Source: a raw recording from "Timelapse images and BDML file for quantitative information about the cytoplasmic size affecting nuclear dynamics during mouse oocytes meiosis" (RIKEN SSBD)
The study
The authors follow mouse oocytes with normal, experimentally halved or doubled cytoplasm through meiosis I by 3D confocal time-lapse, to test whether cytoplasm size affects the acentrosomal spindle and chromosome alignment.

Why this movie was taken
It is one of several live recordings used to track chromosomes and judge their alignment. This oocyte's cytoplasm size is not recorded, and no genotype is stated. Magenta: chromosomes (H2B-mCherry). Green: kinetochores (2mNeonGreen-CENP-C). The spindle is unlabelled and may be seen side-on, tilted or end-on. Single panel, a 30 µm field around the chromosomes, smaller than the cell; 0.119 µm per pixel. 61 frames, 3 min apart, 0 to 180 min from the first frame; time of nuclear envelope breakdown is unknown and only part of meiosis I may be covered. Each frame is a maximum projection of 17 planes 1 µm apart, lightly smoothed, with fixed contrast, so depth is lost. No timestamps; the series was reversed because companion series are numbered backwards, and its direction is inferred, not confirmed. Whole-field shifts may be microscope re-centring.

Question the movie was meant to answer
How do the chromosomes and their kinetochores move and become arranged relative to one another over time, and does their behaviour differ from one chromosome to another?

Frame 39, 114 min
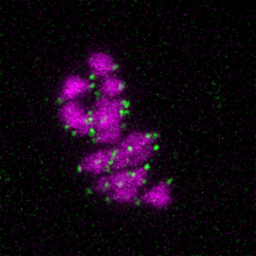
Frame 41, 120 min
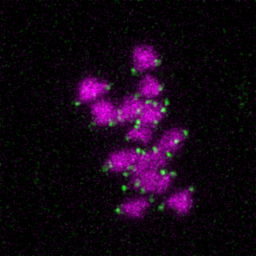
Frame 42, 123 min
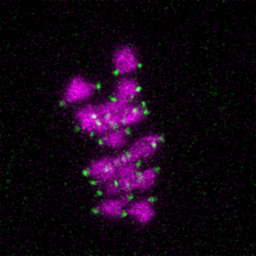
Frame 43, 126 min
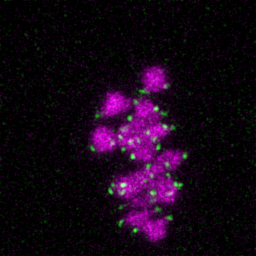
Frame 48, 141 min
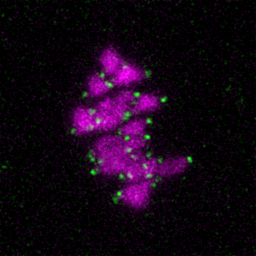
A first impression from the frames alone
Faint off-chromosome 2mNeonGreen-CENP-C haze may mark the otherwise unseen spindle poles. Seen: weak, diffuse, several-micron patches in the CENP-C channel, clearly dimmer and broader than kinetochores and without chromatin. By eye they lie roughly 13-14 µm from the middle of the row, close to the direction in which bivalents are stretched. Their bearing changes from about 20-30 degrees above horizontal at 111-120 min to about 40-50 degrees at 153-168 min, as the stretch axis steepens. Known: mouse meiosis I spindles are roughly 25-30 µm long, with MTOC material and organelles gathered near the poles. Inference: the haze may be CENP-C fusion protein, autofluorescent organelles or other material at the poles. If so, this recording contains a hidden spindle-axis marker that would separate real sliding from tilt, which the notes could not do. The signal is near background and my distances are rough.

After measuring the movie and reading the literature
Faint kinetochore-label glow sits at spindle ends
In two of four filmed mouse eggs in their first meiotic division, a fluorescent tag meant for the chromosomes' attachment sites also shows faint patches about 14 µm away on both sides of the chromosomes, where the two unlabelled spindle ends should be; what the faint material is was not tested.

A mouse oocyte builds its meiosis I spindle without centrosomes, and in this series the spindle is unlabelled. The first reader suspected that a faint haze in the CENP-C channel marks the poles. The decisive controls (tubulin or MTOC co-label, uninjected oocyte, raw z-stack) are not in the dataset. Position can be tested; composition cannot.

Homologous kinetochores are pulled apart along the spindle, so the bivalents give an axis. I measured it from the chromatin channel alone. The brightest green spot away from chromosomes lies within 20° of it in 40 of 41 frames from frame 21, against about 29% expected, and axis-aligned averages show a narrow peak on each side near 14 µm, with nothing in the chromatin channel. Both patches exceed threshold together in 26 of 41 frames, 27.5 µm apart; the same search on five rotated axes found no pair in 179 trials. The patches follow the chromosomes in 20 of 22 large steps, tested without anchoring the search; my earlier correlation was partly built in and is withdrawn.

One other oocyte of three repeats this clearly. In 20160530_L3, pairs appear in 24 of 31 usable frames from frame 59 on, 27-28 µm apart, and are visible by eye. Earlier in that movie no patch is found at any angle, as an end-on spindle would predict, though end-on view is inferred; at its start only one side is bright. L7 is suggestive only: 6 of 31 paired frames and a late one-sided patch. L9, apparently end-on, shows nothing above rotated controls.

Projection, averaging or noise is an unlikely source: patches are seen in single frames, are green only, and disappear when the axis is rotated in the main movie.

The claim I keep is therefore narrow. In 2 of 4 oocytes the CENP-C channel carries weak paired patches where the spindle poles should be. Whether they are the CENP-C fusion on MTOC material, autofluorescent organelles or another green construct is untested. In HeLa, centromere antigens including CENP-C were not moved to poles under NDGA, which argues against simple dynein stripping.

The nearest paper I opened shows Cep192-labelled MTOCs enriched at these poles. What is left as new is seeing the pattern in a kinetochore-label channel; I found no such report, but the likely source paper could not be read and related work displays background-subtracted kinetochores, which would hide it. The practical value is modest: some existing recordings may carry a usable spindle-axis marker.

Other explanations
1) Green autofluorescence of organelles or vesicles gathered at poles, about 35%. For: grainy, very weak. Against: no magenta peak, though a green-only autofluorescence would not give one. Needs an uninjected oocyte. 2) Another green construct, for example mNeonGreen-Cep192 carried over, about 10%: Cep192 recordings are in the archive, but the record lists only CENP-C here. 3) Dynein-driven transfer of kinetochore protein to poles, about 7%: in HeLa, ACA antigens (CENP-A/B/C) were insensitive to NDGA-induced transport. 4) Noise, field-fixed artefact, cell edge or processing, about 3%: paired detections vanish on rotated axes in the main movie and the patch follows the chromatin. 5) Lost chromosomes or fragments: under 1%, no chromatin signal.
Processing: maximum projection can raise background where the cell is thicker and loses depth, but would give a broad gradient in both channels, not narrow green-only pairs. Averaging could sharpen an axis artefact, but patches are seen in single frames and random or rotated axes do not reproduce them. Clipping affects intensity, not position.

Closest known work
PMC12457643 (opened, passages) is nearest: live mouse oocytes with mNeonGreen-Cep192 show MTOCs enriched at spindle poles. Same place and pattern; differs in using a dedicated MTOC marker. Left as new: a weak pole signal in the CENP-C kinetochore channel. PMC4507009 (opened, passages): 2mEGFP-CENP-C with H2B-mCherry in mouse oocytes; no pole haze in matched passages, and displayed signals are peak-enhanced and background-subtracted, which would suppress it. PMC8586017 (opened, passages): CENP-V, a different, microtubule-binding protein, at centromeres, MTOCs and poles. PMC3030593 (opened, passages): several kinetochore proteins move to poles in HeLa under NDGA, ACA antigens do not. PMC7253481 (opened, passages): tdTomato-CENP-C as kinetochore marker, no pole signal in matched passages. PMC7868151 (opened, passages): CENP-C antibodies, no pole localisation found. PMC12214816 (opened): no match for CENP-C. PMC4319955 (not opened, abstract): PLK1 on MTOCs, then kinetochores.

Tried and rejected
Withdrawn: r = 0.87 co-movement (window anchored to chromatin), replaced by the unanchored test. A plate axis from principal components failed in L3 (median 75° from the texture axis); the chromatin texture axis, smoothed over five frames, was used. That axis is itself weakly determined (coherence 0.13-0.19 in the main movie, similar in all movies), so it cannot say when a spindle is end-on. Counter-measurements: single-side detections occur on rotated axes often in L7 and L9 (12-19/31 and 22-31/44), so only pairs are informative there; in L3 f76-91 a -40° rotation still catches 6/16 pairs, because the patch pair sits obliquely to the axis; L3 f59-75 gave a spread of 3.2 µm with a wider search. L3 f21-57 ring excess is -0.37, and L9 0.33 lies within the random maximum of 0.40, explained by cell-edge gradients. The first reader's one-sided link to the old outlier was not supported. Onset and strengthening are not claimed.

